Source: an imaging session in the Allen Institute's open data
# The chosen neuron showed no learning while its neighbours followed the approaching spout

For 24 minutes, one neuron in a mouse's motor cortex controlled the approach of a water spout. The mouse won 66 of 103 trials, and at one point 19 in a row. It looks like a neuron being trained. Yet the cell grew no more active over those trials, and its activity at rest, before the task began, would have won about as often.

The task left its mark on the surrounding cells, which had no control over the spout. They brightened as it came closer, seemed to respond more strongly after the first two dozen trials, and mostly fell back once water arrived. Beneath all this ran slow waves, shared by every recorded cell, that helped to push the spout forward. Unusually, every completed trial also ended with a pulse of blue light, whose biological target is not recorded.

## The circuit and the experiment

Layer 2/3 of primary motor cortex is a recurrent network of excitatory and inhibitory neurons. It combines input from sensory cortex and thalamus and passes the result to the deeper layers that command movement. A brain-computer interface asks whether reward can single out one cell in this network. Often it can. In a study of this task in ten mice, the chosen cell's response grew on average 2.2-fold within 40 trials while most other cells changed little (Daie et al., 2026, preprint).

This session comes from one five-month-old male whose excitatory neurons made the calcium indicator GCaMP6s. Its earlier training is not recorded. Twenty-two hand-picked cells were followed 19 times a second, 125 micrometres deep, near the top of layer 2/3. One was the conditioned neuron. The other 21, from the same 0.8-millimetre field, are called its neighbours here. Activity is given as brightness in percent above each cell's own slowly changing baseline, and differences are given in percentage points. Each signal includes glow from the neuropil, the mesh of axons and dendrites around the cell body.

A tone opened each trial. Whenever the conditioned neuron's brightness passed a threshold, the spout, or port, stepped towards the mouth, faster for a brighter cell. Nine steps within ten seconds brought it into position, and a lick then released water. The next trial waited until the cell had been quiet for half a second. The mouse first rested for four minutes, received twelve light pulses without a task, and won eight easier trials in a median of 2.1 seconds. The threshold was then raised slightly and the port slowed by about 30% for the 103 main trials, in which a win took a median of 6.2 seconds.

Replaying the conditioned neuron's signal through the port's rule reproduces 99 of the 103 outcomes, with a typical timing error of 0.06 seconds. That confirms which cell was in control and that the clocks agree. It also lets us ask what an imaginary port would have done under other conditions.

## Slow waves run through every cell

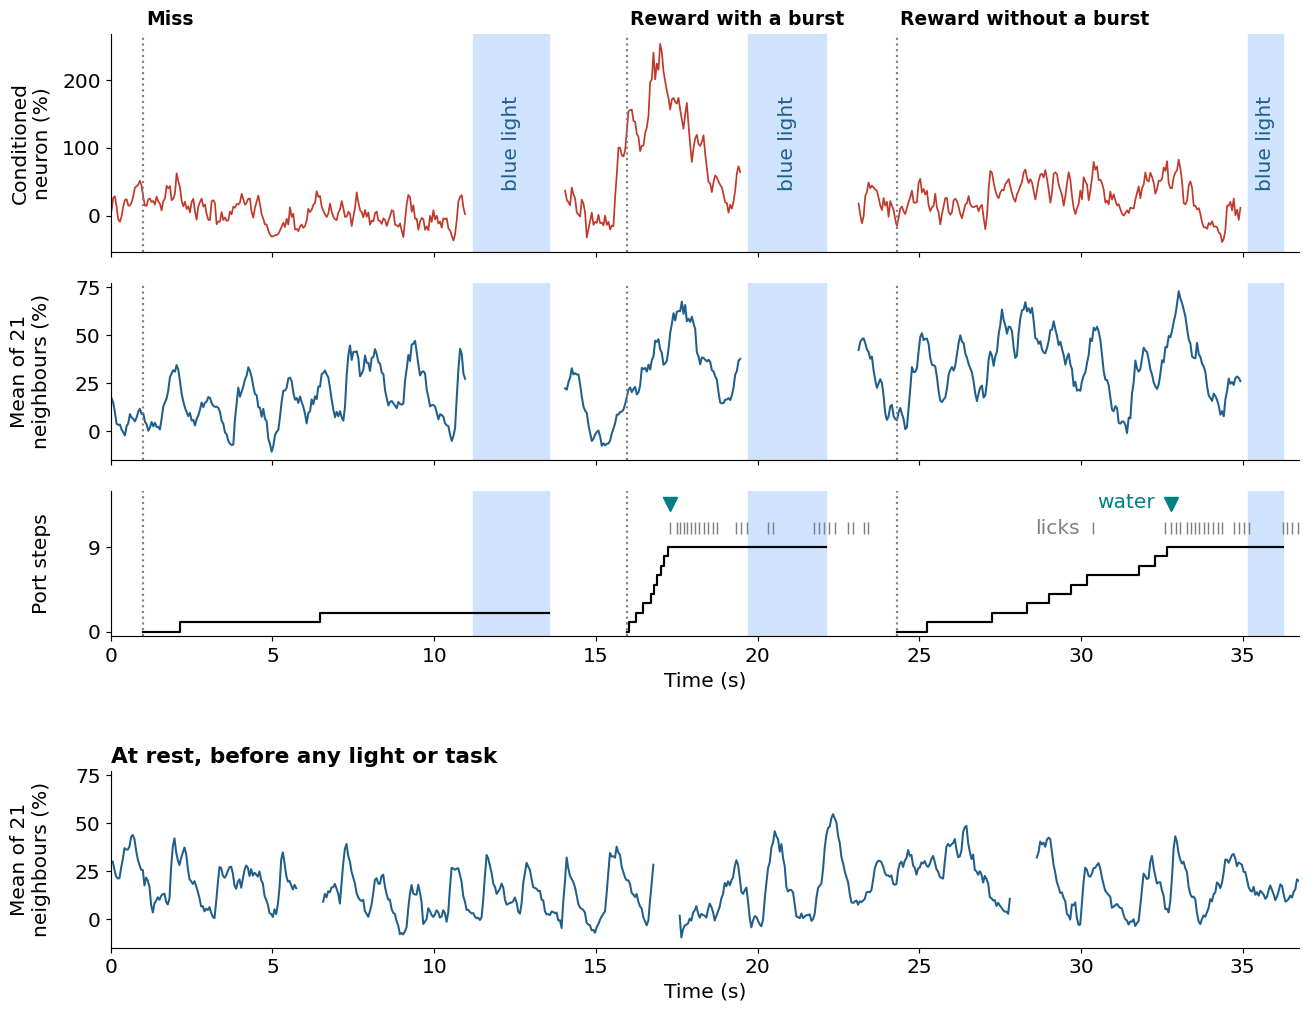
The figure shows three consecutive trials, with dotted lines at the tones, and a stretch of rest below. The neighbours rose and fell together in waves that came about every 1.5 seconds, lasted half a second and stood about 29 points tall. Their rate was the same at rest and while the mouse waited for the port, 0.66 and 0.67 per second. The rhythm was loose, and the tone reset it weakly at best.

All 22 cells took part. At crests timed from the other cells, each rose by 11 to 29 points, the conditioned neuron by 19. Brain motion is an unlikely source, since the waves barely correlated with displacement in any direction (0.12 at most).

The waves reached the outside world. Leaving aside the final two seconds of successful approaches, 68% of 343 port steps fell in the upper half of a wave, where chance gives 45 to 54%.

So uniform a signal probably comes largely from the neuropil, whose fluorescence is known to follow the local electrical field and its slow oscillations (Tort-Colet et al., 2023). The likely source is synchronous synaptic activity in a quiet animal. Some related mouse lines show brief epileptiform events, at a somewhat lower 0.1 to 0.5 per second (Steinmetz et al., 2017). Without an electrode that possibility cannot be excluded here.

## Training did not raise the conditioned neuron's output

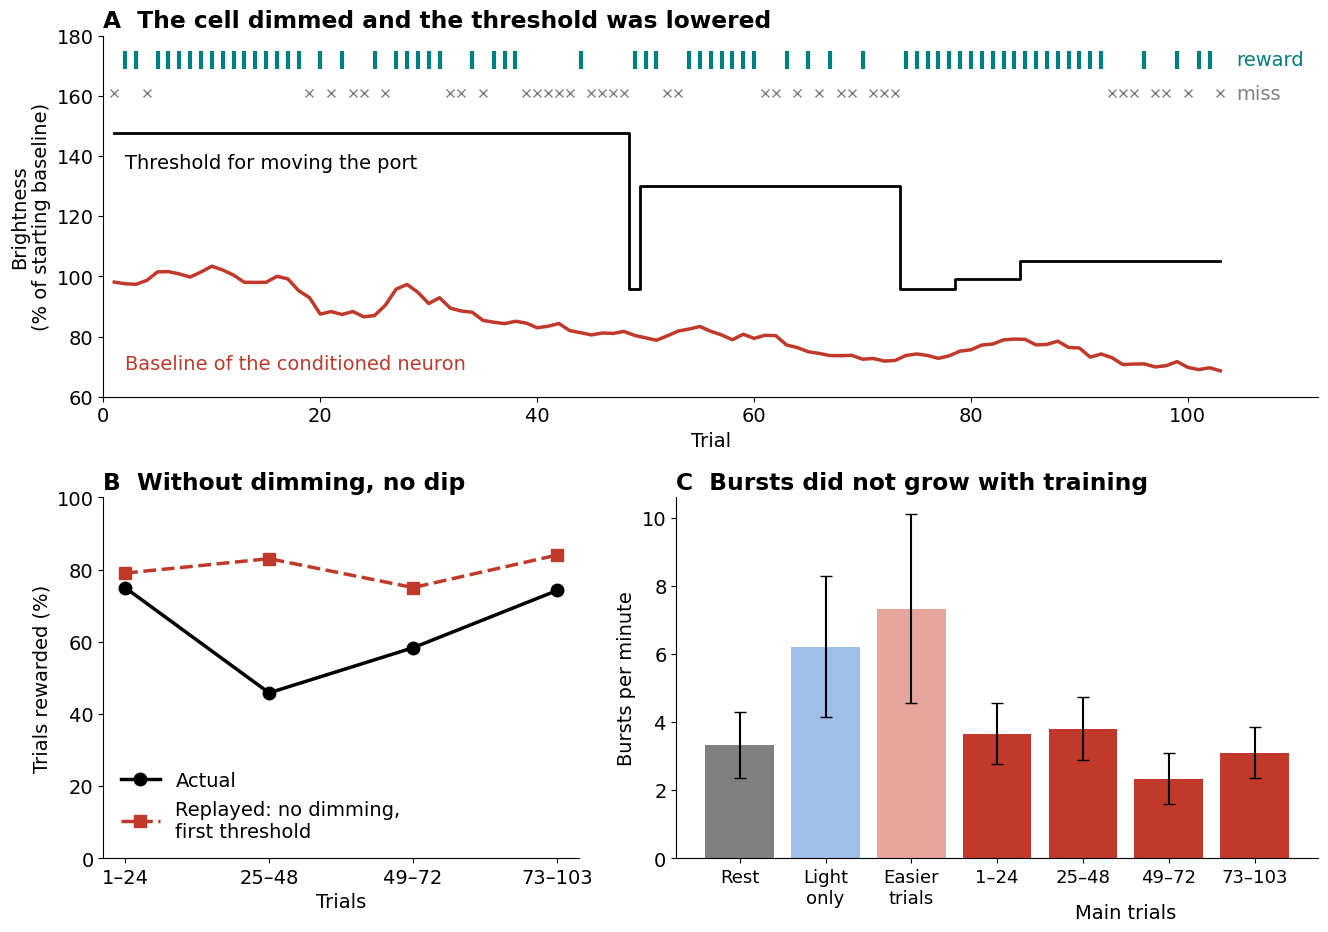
The conditioned neuron fired occasional large bursts, defined here as rises of more than 150%. It made 3.3 per minute at rest, and 3.7, 3.8, 2.3 and 3.1 per minute in four successive stretches of the main trials (panel C, with counting errors). Its mean activity had no upward trend across trials (rank correlation −0.11), nor within the first 40, where learning is usually seen. Its resting activity, replayed against the same relative thresholds, would have won 60% of trials, with an uncertainty of about 47 to 73%. The mouse won 64%, so a modest gain could have gone unseen.

The cell was busiest just before the main trials, with 6.2 bursts per minute between the first light pulses and 7.3 in the easier trials, five of which would have been won within about three seconds even under the harder rule. With only 16 bursts, this rise over rest could be chance (p = 0.08). It began before any reward and did not last.

Success dipped and recovered during the main trials, from 75% to 46%, 58% and 74%. The main cause was the signal's brightness. The cell's baseline dimmed by 30% over the session, so a fixed threshold slid out of reach (panel A). The neighbours dimmed too, by a median of 22%, while the focal plane held within a few micrometres. Bleaching of the indicator is the likeliest reason.

Twice, after runs of misses, the threshold was lowered, and the 19 straight wins came directly after the second cut. With the cell's dimming undone and the first threshold kept throughout, the same activity wins 79%, 83%, 75% and 84% (panel B). Neither a slump nor a clear improvement remains.

## Nearly half the rewards came without a large burst

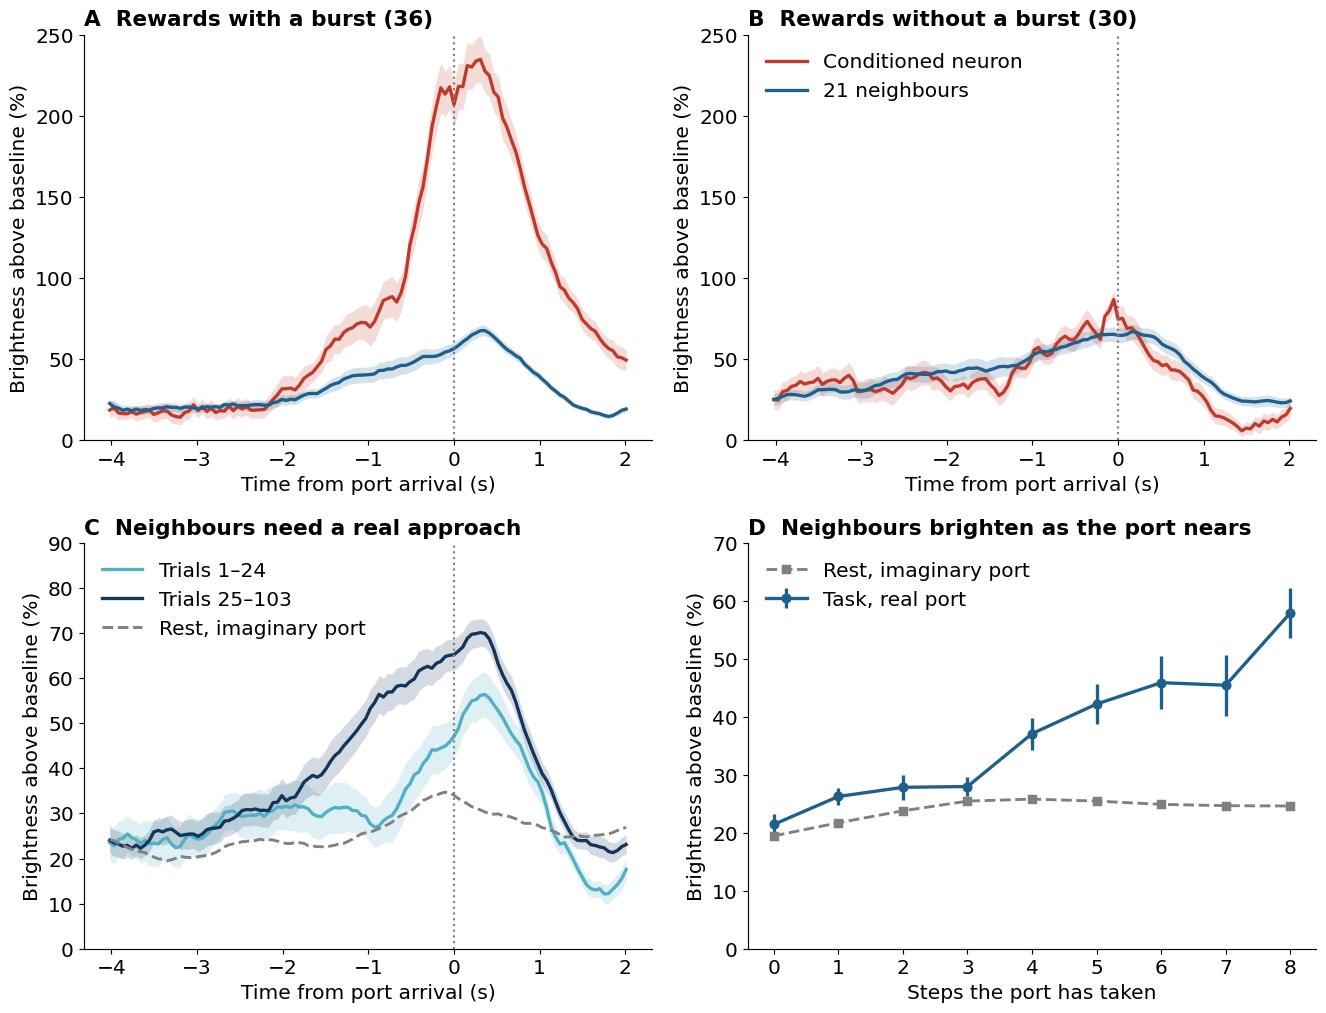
The port arrived in two ways (panels A and B; shading shows standard errors). In 36 wins the conditioned neuron burst near arrival, averaging 206% in the second around it, and the port took about five of its nine steps in the last second. A burst almost guaranteed water: only one of the 37 misses contained one.

In the other 30 wins the cell averaged 67% at arrival, against 64% for its neighbours. It ranked eleventh of the 22 cells, and the port crept in. The two kinds of win are ends of a continuum. Setting the definition of a burst at 100% or 200% leaves 14 or 37 wins without one.

The creeping wins depended on flicker. A single bright image could trigger a step, so the cell only had to come near threshold for measurement noise to do the rest. When the signal is averaged over a quarter of a second, 34 of the 36 burst wins still arrive within two seconds of their real time. Only 2 of the other 30 do.

Yet the cell was often active on these trials. In about two-thirds of them, against a quarter of the misses, it outshone its neighbours by 50 points for half a second at some moment. A simulated cell carrying only the shared signal and noise collects about half of the creeping wins. The rest probably needed these smaller events of the cell's own.

This matters for learning. Reward can teach a network which cell counts only if reward depends on what that cell does differently from the rest. Here a sizeable minority of rewards did not, and that may be one reason the cell stayed as it was.

## The neighbours follow the approaching port

The tone did little. The neighbours' mean changed by 2 points, and no cell responded reliably once the number of cells is allowed for. The approach was another matter. All 21 neighbours brightened around arrival, and their mean went from 27% during waiting to 61%. Much of so widespread a rise may come from the neuropil rather than from spikes in these cells.

Some rise is expected for a dull reason: the port arrives when the conditioned neuron is bright, and the cells share a signal. The rest period measures that effect. At the arrivals of an imaginary port, the conditioned neuron was as bright as in the task, 138% against 143%, but the neighbours reached only 33% (panel C). Nor were the neighbours echoing the conditioned neuron. Across real wins, the size of its response said nothing about theirs (correlation −0.02).

What they followed was the port's progress (panel D). They stood at 21% before the first step and 58% after the eighth, whereas with the imaginary port they levelled off near 25%. They gained about 4 points per step, mostly from the fourth step on, and time elapsed in the trial added nothing further. The climb also appeared on misses that came close, from 25% to 42%, so it did not need water. It was much weaker, 22% to 31%, when the port had stalled for more than a second, though a dim field is itself one cause of stalling.

The mouse was probably moving too. Its tongue touched the port before arrival on 47 of the 66 wins. The brain shifted by about 0.8 micrometres at arrival, and such shifts went with brighter neighbours (correlation 0.41). Displacement itself does not explain the rise, because the neighbours still reached 57% at arrivals with almost no shift.

The probable mechanism is that the mouse senses the port, which in the published task carries a pole for the whiskers, and readies its body to drink. Motor cortex would then receive both the sensation and the signals of movement. This session cannot separate those from expectation or arousal. Because the conditioned neuron shares the field's glow, an approaching port might even help to pull itself in. Any such loop was too weak to lift success clearly above the resting prediction.

## The neighbours' rise may have grown early in the session

In the first 24 trials the neighbours rose only in the last second before arrival. Later they began nearly a second sooner (panel C above). Their activity in the final two seconds grew from 34% to 50%, and nearly all the cells shared the trend. The conditioned neuron showed none in the same window (rank correlation 0.01).

The change was not confined to the approach. Activity also grew just after water, from 55% to 68%, and during drinking, from 15% to 23%, while activity during waiting stayed at 27%. The whole response around reward thus became larger as well as earlier. Dimming could mimic such a change, since a fainter cell needs more help from the shared signal to win. But the rise stayed at 50% in the last stretch, when the threshold was easiest.

The evidence is modest. The trend across wins was 0.30 (p = 0.015), it was one of several examined, and there was no further growth after one early shift. One guess is that the mouse learned to respond sooner to an approaching port without learning how to summon it. It may simply have begun to move more vigorously.

## Water ends the shared rise

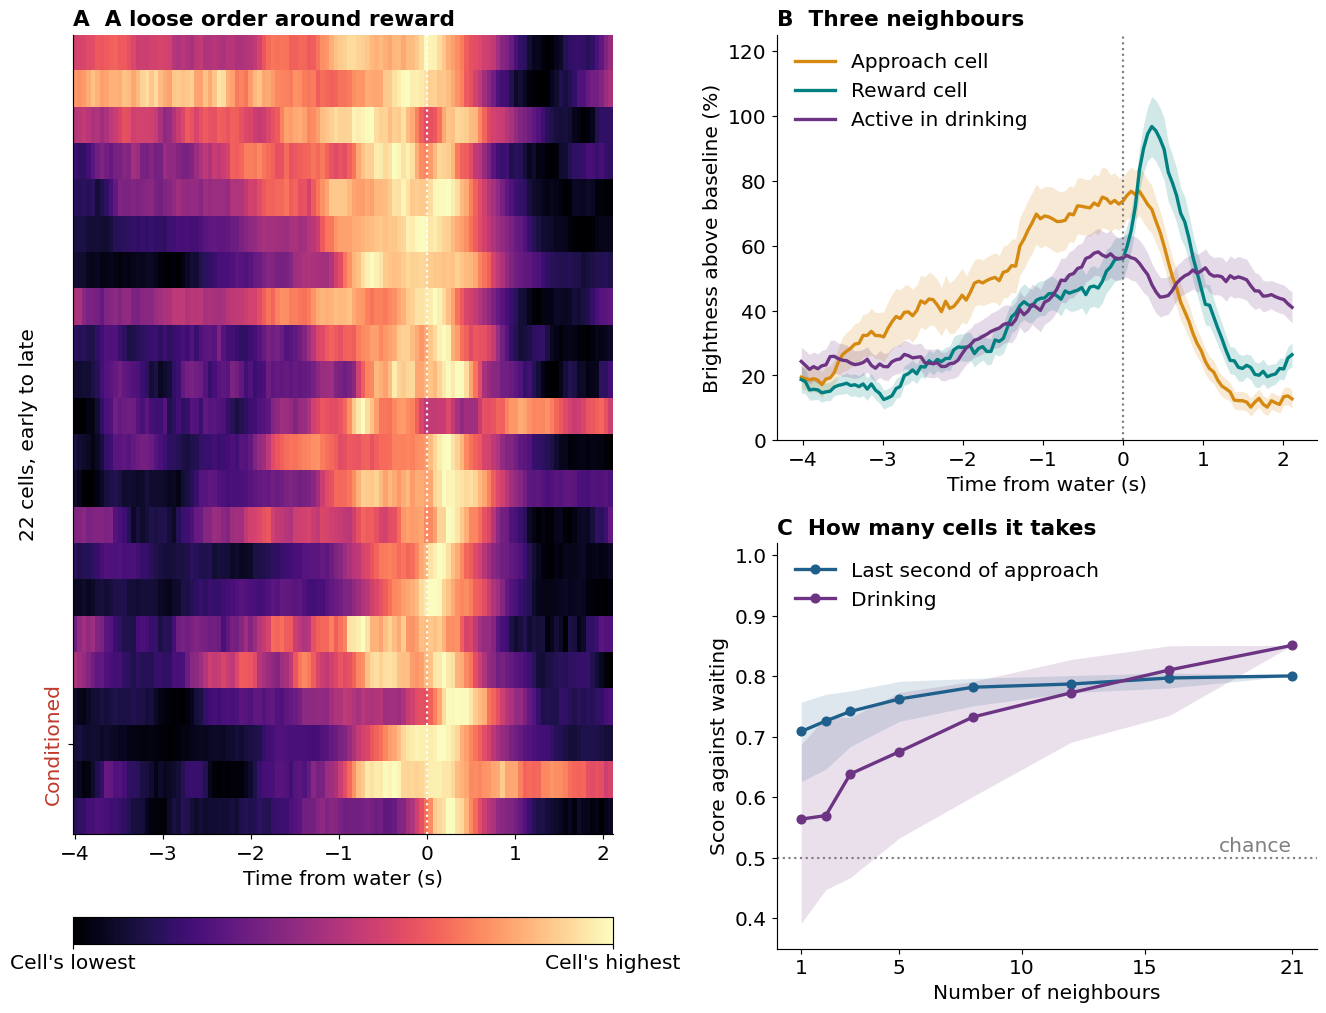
Within the common rise, cells kept a loose order, from those that ramped during the approach to those that peaked after water. Panel A sorts the cells on half the wins and displays the other half. The order repeated between random halves with a rank correlation of 0.62. The conditioned neuron was among the later cells, so its bursts did not generally start the rise.

Then the field subsided. The neighbours fell from 64% just after water to 21% between 1.3 and 2.1 seconds later, about their level before the tone. The mouse was still licking five times a second. Six neighbours dropped reliably below their waiting level, by 10 to 26 points, and only one stayed reliably above it, by 23 points (panel B). Most of this activity therefore has more to do with obtaining water than with rhythmic licking. Plausibly, the drive from orienting and posture ends once the mouse settles to drink. Local inhibition may add to the fall.

Two neighbours jumped just after water, by 36 and 39 points on average, but apparently for different reasons. On 41 wins water followed the first tongue contact within half a second, and on 25 the tongue had touched earlier. One cell reached the same level either way, 84% and 82%, because it rose at the first touch, wet or dry. It probably marks contact or the start of licking. The other barely responded to a dry touch, and reached 100% after prompt water but only 54% when the tongue had touched earlier. Pyramidal cells in motor cortex are known to respond to novel rewards (Lee et al., 2022). That this one favours water with little warning is only a guess.

## Most cells report the approach, but fewer report drinking

The approach and the drinking are represented differently (panel C above). The score there is the probability of correctly telling one second of either from one second of waiting, on trials not used for fitting. Chance is 0.5, and shuffled data seldom exceed 0.58. Shading spans most random choices of cells.

For the last second of the approach, a typical single neighbour scored 0.71, five scored 0.76, and all 21 scored 0.80. Their plain average scored 0.78. Extra cells added little because they carry much the same signal. The conditioned neuron alone scored 0.94, as expected of the cell that moves the port.

For drinking, a typical neighbour scored 0.56, five random ones scored 0.68, and all 21 scored 0.85. Their plain average was near chance, at 0.51. Large random groups did better mainly by including the few telling cells, since three well-chosen neighbours scored 0.84. The approach is thus mainly a change in how active the whole field is, and drinking is a change in which cells are active. A common input would produce the first, and inputs that differ from cell to cell the second.

These cells gave no detectable advance notice of success. All 22 together, in the two seconds around the tone, predicted the trial's outcome at 0.46, which is chance.

## The blue light left no clear mark on activity

The light came about two and a half seconds after water, or straight after a miss. Pulses lasted 0.9 to 3.5 seconds and filled 16% of the task. The detector was blind during them, so the cells' responses to the light itself, and to failure, are unknown.

When imaging resumed, the cells seemed briefly silenced and then seemed to rebound. This was an artefact: the microscope had lost track of them in the dark. Where tracking had already recovered, the neighbours stood at 22% within a second of the light's end and 24% a second later. Longer pulses left no larger after-effect (rank correlation −0.05). Baseline brightness did fall by 12% between rest and the first pulses, then partly recovered, so the light may have contributed to the dimming.

The mouse had been injected with a virus that the records do not name. Repeated blue pulses have been used to switch on an inhibitor of CaMKII, an enzyme needed for synaptic strengthening (Widmer et al., 2022). Such a tool could leave ongoing activity intact while preventing learning, which would fit this session. That is only a guess. The mouse could equally have been a control, and no trials were run without light.

## What this session shows

In this one mouse, upper layer 2/3 distinguished waiting, approach and drinking, and it tracked the port's progress whether or not the conditioned neuron burst. That neuron supplied bursts at about its resting rate, and its smaller events, shared activity and noise supplied the remaining wins. The absence of detectable learning has at least three candidate causes: a reward not always tied to the cell, a threshold that kept shifting relative to a fading signal, and whatever the light was meant to do. One session cannot choose among them. It does show that a good reward rate, and even a striking recovery, can occur without any detectable gain in control over the neuron.

